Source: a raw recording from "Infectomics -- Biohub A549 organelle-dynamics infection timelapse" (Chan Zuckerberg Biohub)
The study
Live A549 human lung adenocarcinoma cells carrying fluorescent reporters were filmed in 3D on Mantis, a combined label-free and light-sheet microscope. With this marker the conditions are uninfected (well B2), dengue virus at MOI 5 (B3) and Zika virus at MOI 5 (B4), 81 fields each.

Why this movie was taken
It is one field of the Zika well, part of a systematic collection for comparing cells across conditions; it was not chosen for what it shows and may be uneventful. Left panel: fluorescence, green = CAAX-mScarlet (plasma membrane), magenta = H2B-IFP (nucleus). Right panel: label-free phase of the same field, one plane. No channel reports which cells are infected. 11 frames, 120 min apart, from 5 h to 25 h after infection (taking the archive's 'hours post perturbation' as the first frame); 0.260 µm per pixel. Fluorescence is a projection that may not span the cells' whole depth, shown with gamma 0.7 and fixed contrast; the brightest parts can saturate. Bleaching, drift and focus are uncorrected. Fields of one well can overlap, so they are not independent replicates.

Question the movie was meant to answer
Do the shape, membrane, nuclei, number and arrangement of cells in a Zika-exposed well change between 5 and 25 h, and if so how and when?

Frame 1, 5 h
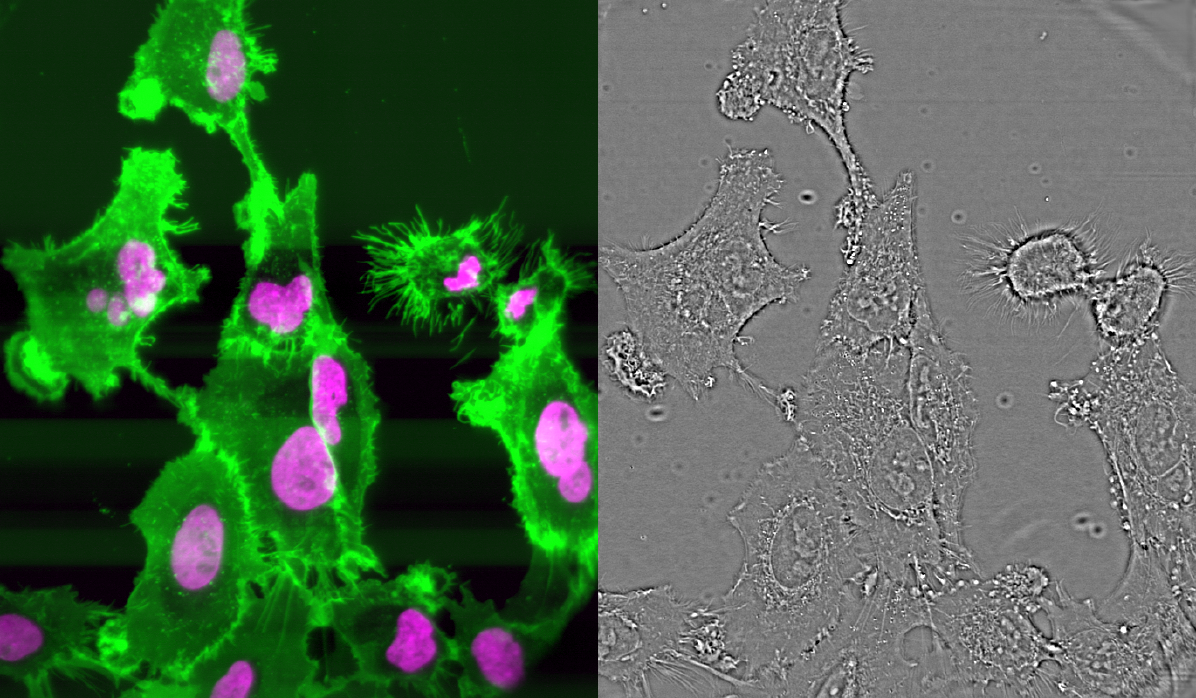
These A549 cells are a motile lung epithelial tumour line. CAAX-mScarlet is lipid-anchored to the inner face of the plasma membrane, so it outlines edges, protrusions and contacts, while H2B-IFP sits in chromatin and reports nuclear shape and compaction. In other work, Zika enters by endocytosis, replicates its RNA on remodelled ER around the nucleus, and releases progeny from roughly 12 to 24 h, sometimes with vacuolation, rounding and death. The film asks whether such changes appear, but neither reporter shows which cells are infected.

At 5 h the culture looks viable and is still proliferating. Most cells are flat and adherent, joined in a loose, subconfluent sheet with open space to spread into. Spiky edges, ruffled membrane clumps and long thin tails suggest active protrusion and retraction. Two adjoining rounded cells, each with a small, dense chromatin mass, are probably daughters finishing mitosis; the hair-like fibres around them are likely retraction fibres that keep a rounded cell tethered to its substrate. Dying cells could also round and condense, so respreading will be the test.

One cell to their left has a lobed nucleus with several small satellite bodies, probably micronuclei from earlier faulty segregation, which is common in tumour lines. Such defects already present should not be credited to Zika.

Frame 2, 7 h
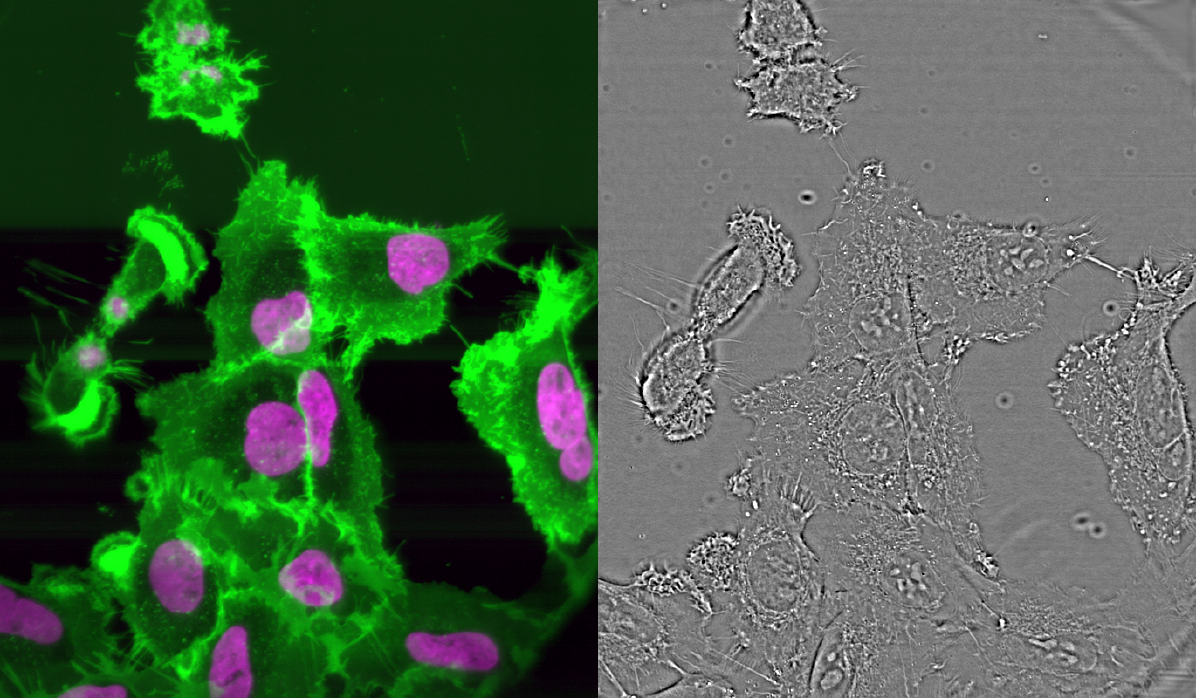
The culture is still dividing, and the respreading test from 5 h favours mitosis over death. Where the rounded pair sat, there is now a flat cell with a full, decondensed nucleus and visible nucleoli, joined to the central island. It is most likely one daughter back in interphase; a thin strand runs from it toward the right-hand cells, where its sister was, but I cannot identify the sister's nucleus.

Two more cells have probably divided. The top cell has been replaced by two small, ruffled cells with small, pale chromatin masses. The cell with the lobed nucleus and satellite bodies has become a narrow-waisted pair. Each half pushes a broad ruffle outward, as daughters do when crawling apart, and severed membrane fibres mark the old footprint. If so, its abnormal nucleus did not block division, though the small, dim chromatin leaves segregation errors or incomplete depth coverage possible.

The other cells rearrange contacts and keep intact nuclei, with no clear vacuolation or death attributable to Zika.

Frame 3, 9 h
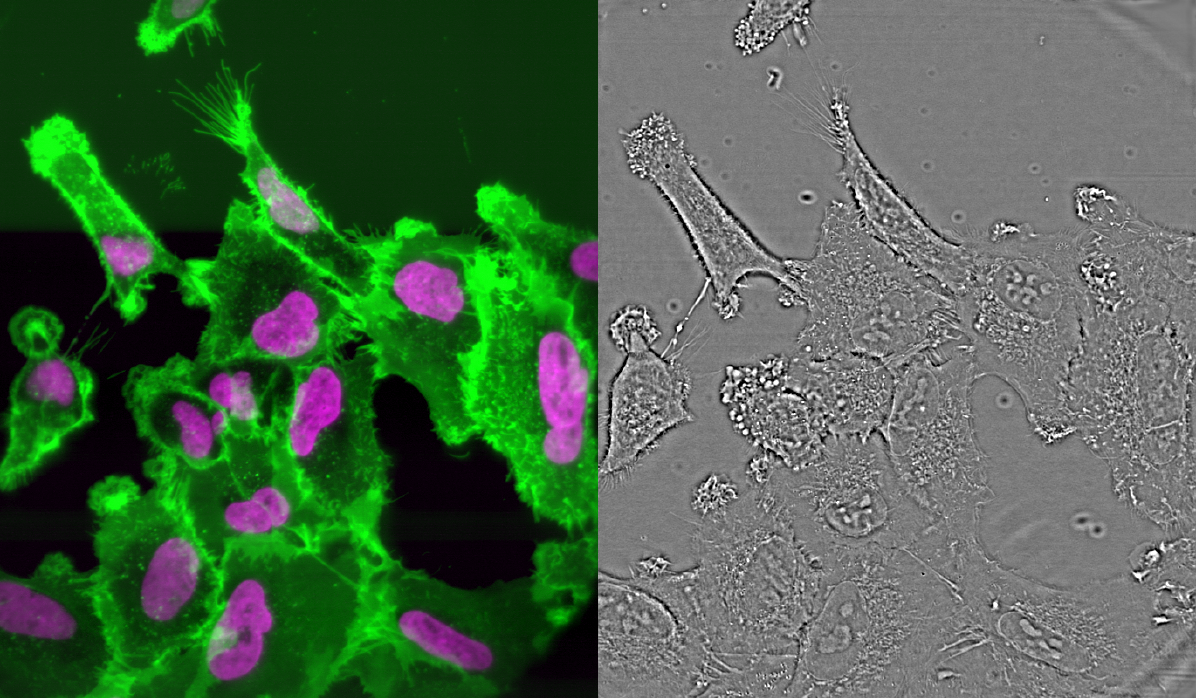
Proliferation and migration still dominate. The narrow-waisted pair has resolved into two separate cells with full-sized, decondensed nuclei, which supports division and makes gross chromatin loss unlikely. The longer daughter crawls away behind a ruffled front and has touched the central island, but the pair has not fully parted. Both nuclei taper toward a strand about 20 µm long that carries faint H2B-IFP from one to the other, so it is probably a chromatin bridge running through a late intercellular bridge. The mother already had satellite chromatin bodies at 5 h, so faulty segregation looks like a habit of this lineage.

One of the top daughters has probably migrated into the island. It is now spindle-shaped, with a fan of retraction fibres marking where its rear was recently attached, while its likely sister stays near the field edge.

In the island, the cell with the large round nucleus has probably divided too: two cells with smaller nuclei occupy its place, one ruffled and respreading. One nucleus is lobed, with a small chromatin body nearby, suggesting a segregation error. The right-hand cells now share a broad contact with the island.

None of this points specifically to Zika.

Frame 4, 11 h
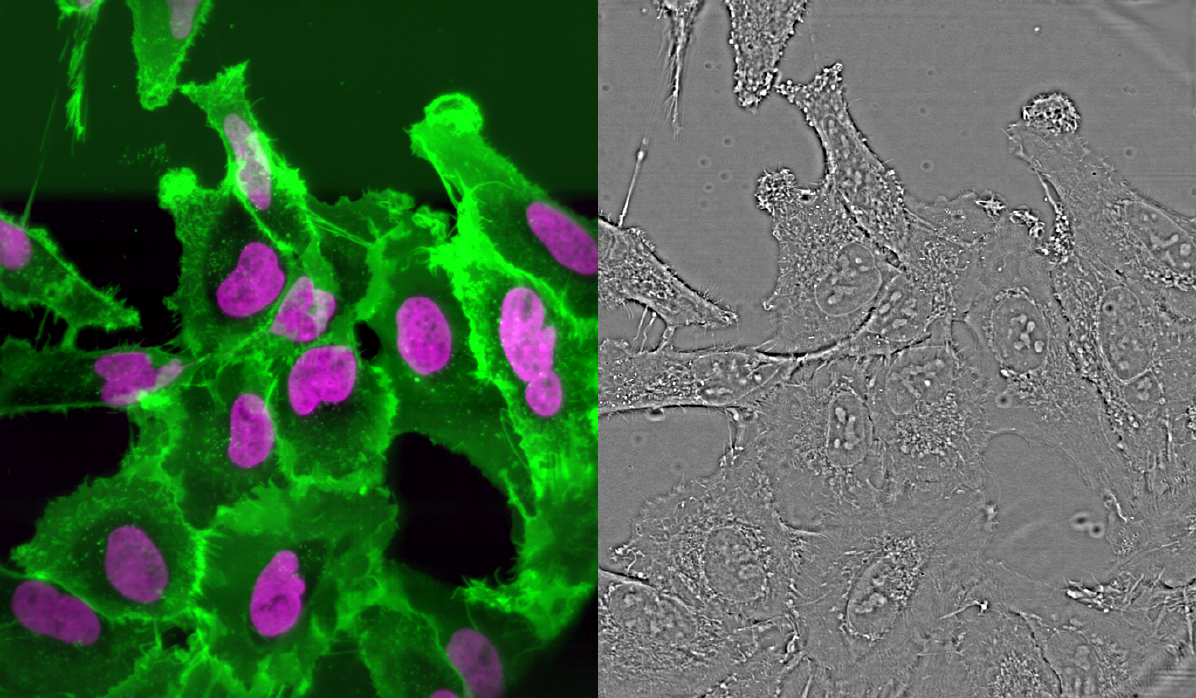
Two daughters in the island have separated without fully disentangling their chromosomes. The pair inferred at 9 h has moved apart: one cell is elongated toward the open space, the other is wedged among the island cells. Their nuclei are lobed and taper toward each other, and a continuous H2B-IFP thread about 25 µm long joins the tips. Its signal is well above what bright membrane alone gives in this channel, so it is very likely a chromatin bridge, which strengthens the segregation-error reading. In other work, such bridges survive a median of about 10 h after mitosis and break mainly through the actomyosin pull of migrating cells (PMC7347108). Nothing here ties this one to Zika.

The other cells continue to migrate. The spindle-shaped cell has replaced its fan of retraction fibres with a broad, ruffled end, so it has probably reversed direction. The earlier separated sisters have probably moved too, with a long strand still stretching from one at the left edge.

Nucleoli remain visible and cells stay well spread, with no clear vacuolation or death.

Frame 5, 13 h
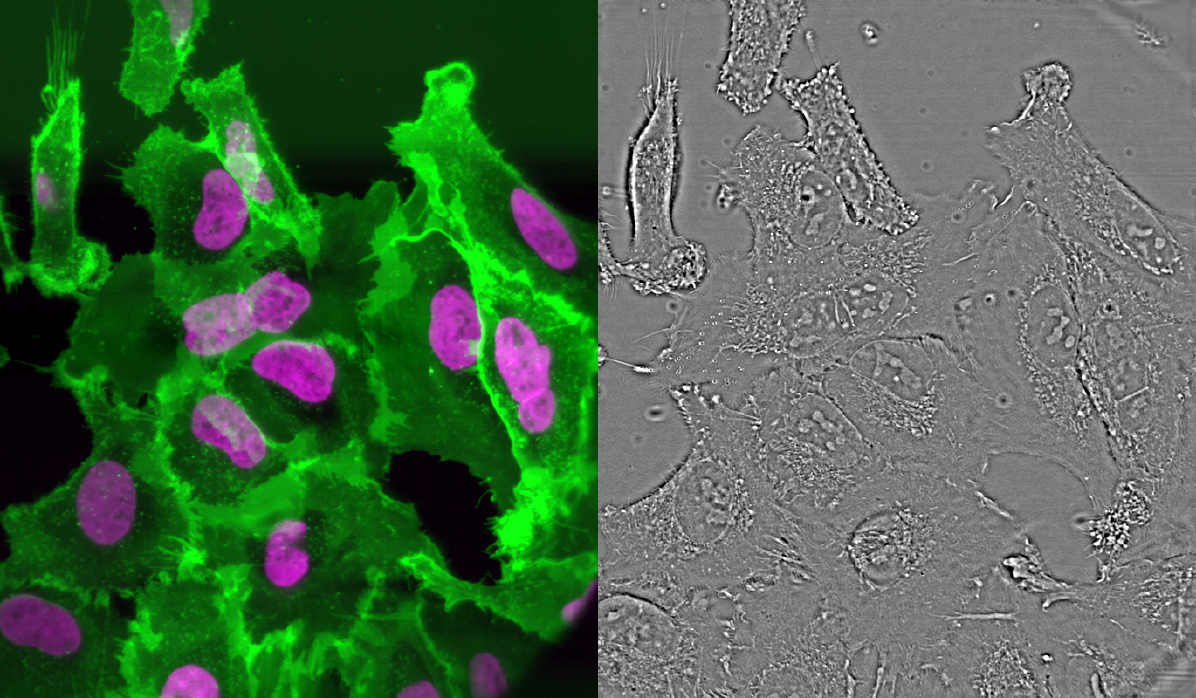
The likely sister cells joined by the chromatin bridge have come back together rather than pulling apart. The elongated daughter has lost its stretched shape, and a broad, thin lamella now fills much of the open space beside the island. Two nuclei with visible nucleoli sit touching or overlapping there, and I see no clear membrane between them. The bridge may have held the sisters together until cytokinesis failed, leaving one binucleate cell; in other work, unresolved chromatin bridges can make the cleavage furrow regress in this way (PMC8699595). Simple overlap could look the same. No thread is resolved between the touching nuclei, so whether the bridge broke, retracted or lies hidden between them is unknown.

Migration continues: at the left, a narrow cell advances behind a ruffled end, trailing retraction fibres, and the small hole within the island has closed.

One nucleus in the lower island has become smaller and kidney-shaped, ringed by dense perinuclear material. In other work, Zika's compartments bend nuclei into a bean shape, and mature ones rise from about a quarter of infected cells at 12 h to most at 24 h (PMC8699624). Early mitosis or mechanical deformation could do the same, so one cell is only a candidate. Other cells remain well spread, with no clear death.

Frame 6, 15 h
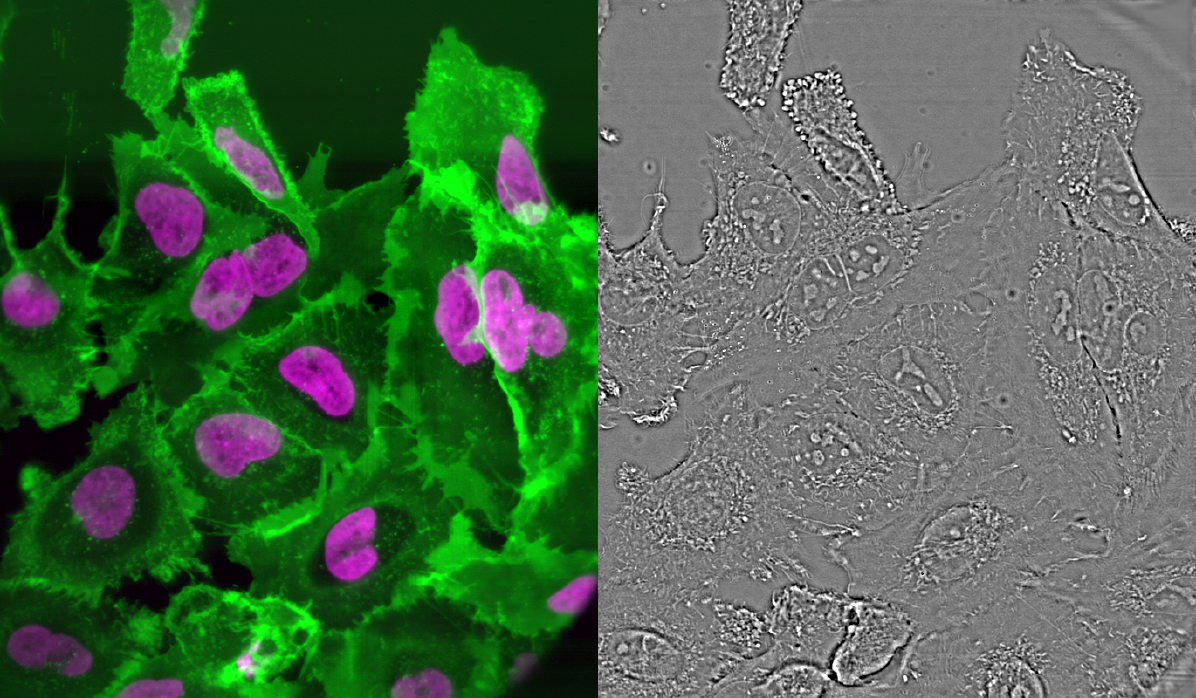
The sheet is closing its gaps by spreading rather than retreating. Broad lamellae from the island and right-hand cells have covered most of the large hole between them, leaving small openings. The narrow cell at the left has flattened beside the island, trailing thin tails, and the upper right cell has opened its narrow tip into a wide lamella.

The lower island nucleus is still notched but larger, with uncondensed chromatin, which argues against early mitosis. A CAAX-poor zone with puncta fills the notch, where crowded organelles or a Zika replication compartment could press on it; neither reporter separates these.

The two overlapping nuclei have moved together, favouring one binucleate cell. On the right, a lobed nucleus now carries a round lobe on a narrow neck, probably from deformation of an already abnormal nucleus.

Near the bottom, a cell is most likely finishing division. In phase two raised bodies sit side by side with a sharp cleft between them, and a small, bright, compact chromatin mass lies at the cleft, much as the rounded daughters looked at 5 h. Only part of the chromatin may be in the projection. A dying cell could also condense its chromatin, but the smooth bodies show no grape-like fragmentation.

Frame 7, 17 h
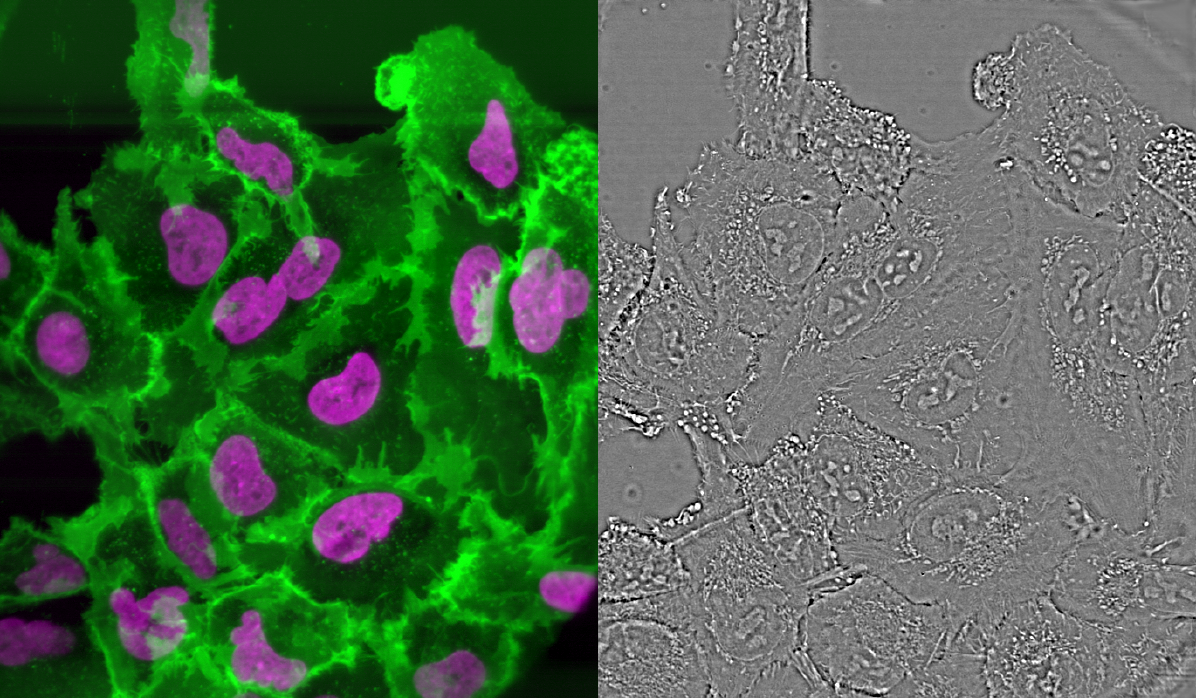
The bottom cell I flagged as possibly dying has more likely divided. The raised, ruffled cell with its small bright chromatin mass is gone without leaving a corpse. Flatter cells with uncondensed, irregular nuclei occupy the area, and the lower left holds about one more nucleus, although these cells also moved and one could have migrated in.

Spreading has sealed the last small opening at the centre of the sheet, with thin lamellae now meeting or overlapping. Nuclear shape is proving dynamic: a cleft nucleus near the bottom has become a broad oval, while the central one has become kidney-shaped. This reversibility fits mechanical or organelle pressure and weakens indentation as a Zika sign, without excluding infection.

The likely binucleate cell's two nuclei now lie end to end, touching through a tapered tip; no membrane visibly separates them, although a residual chromatin link remains unproven.

The upper right cell stays well spread, with a ruffled knob at its margin. At the right edge, a raised, densely granular cell deserves watching, but its chromatin is not visible.

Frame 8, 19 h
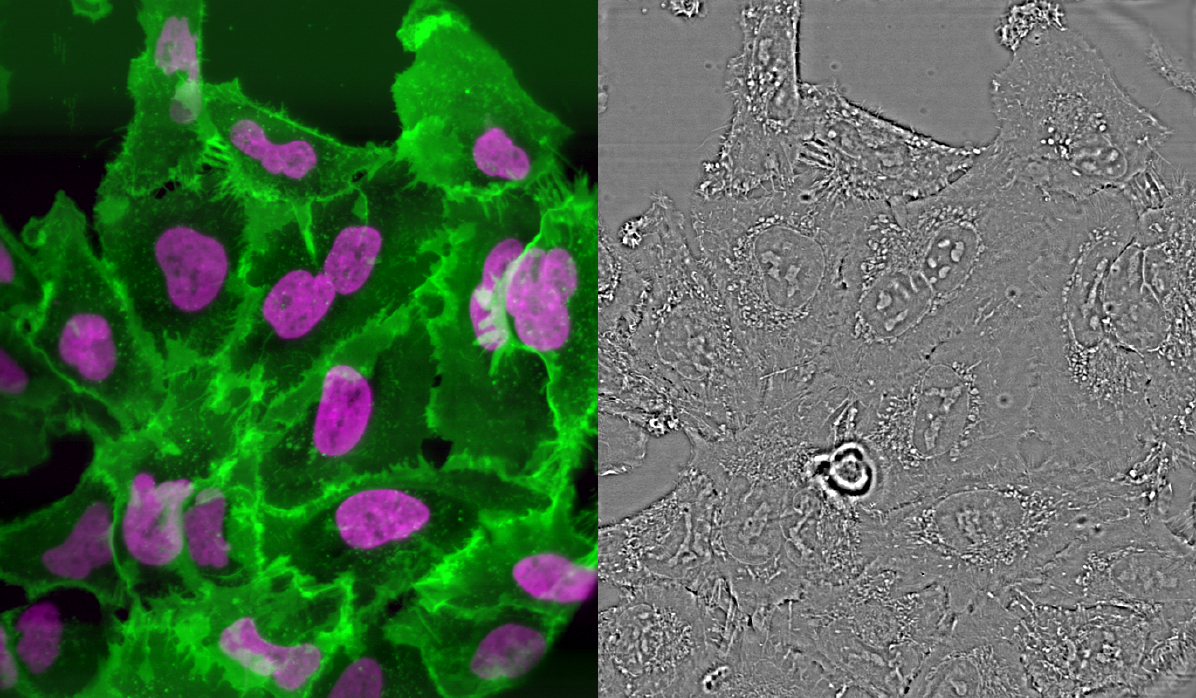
A cell has probably been lost from the lower left of the sheet, the first sign of death here. The rounded nucleus with bright chromatin spots that lay there at 17 h no longer has a match among the nuclei around it, and neighbours now cover its place. Directly over the spot, phase shows a compact round body without matching H2B-IFP signal, so the cell has probably rounded up and lifted above the projected depth. Rounding for mitosis is possible but less likely, because the mitotic chromatin seen earlier stayed in view.

The sheet is still remodelling by migration, and its seals prove reversible: small openings have reappeared along the central seam that closed by 17 h, so the thin lamellae meeting there probably slid or retracted rather than forming a stable junction. At the upper right, the granular cell has left open space and retraction fibres, suggesting that it pulled away; its fate is not visible.

At the bottom, the lobed nucleus left by the 15 h division trails a thin H2B-IFP thread out of view, probably a chromatin bridge to its sister.

The likely binucleate cell's two nuclei have travelled together again, keeping their tapered contact, which strengthens the case for a shared cytoplasm or a persistent chromatin link. The central kidney-shaped nucleus has straightened into an oval, again showing that indentation here is transient.

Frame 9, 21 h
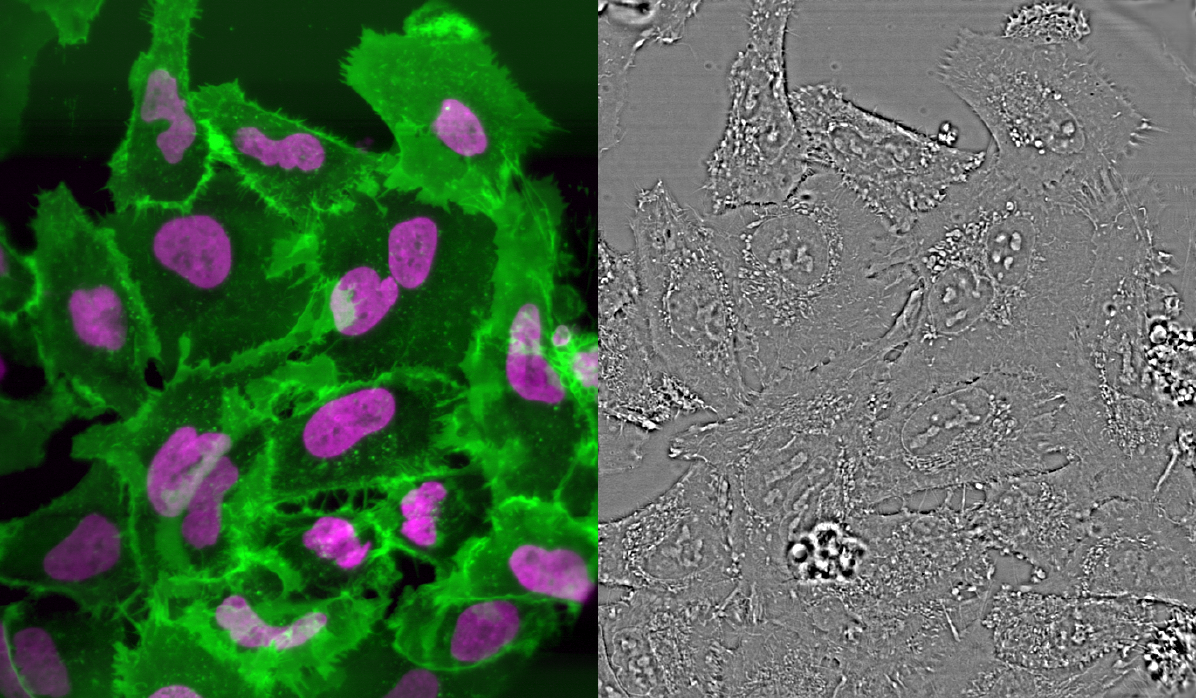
Division and death now appear side by side. In the lower centre, the cell with the large oval nucleus has most likely divided: two smaller nuclei with brighter, lumpy chromatin occupy its place, and together they hold about as much H2B-IFP signal as the mother did. Their cells are reattaching, with membrane strands spanning new gaps that probably opened when the mother rounded. This fits chromatin still decondensing after mitosis, though I did not see metaphase.

At the right edge, a cell has probably died by apoptosis, the first case with visible chromatin fragments. The multilobed nucleus is gone, and CAAX-lined blebs now sit beside rounded H2B-IFP fragments and a granular cluster in phase. The dying cell is most likely the one with that abnormal nucleus, although the granular neighbour remains possible. The surviving nucleus alongside is bent and overlaid by membrane. Zika could cause death at this time, but so could earlier segregation errors.

Two similar clusters in phase lack matching chromatin. The one at the lower left lies about 20 µm from where a round body had lifted off by 19 h and is probably that cell, now broken into blebs; its missing nucleus has not reappeared. The one near the lower right corner could be another corpse or debris. The likely binucleate cell keeps its paired nuclei.

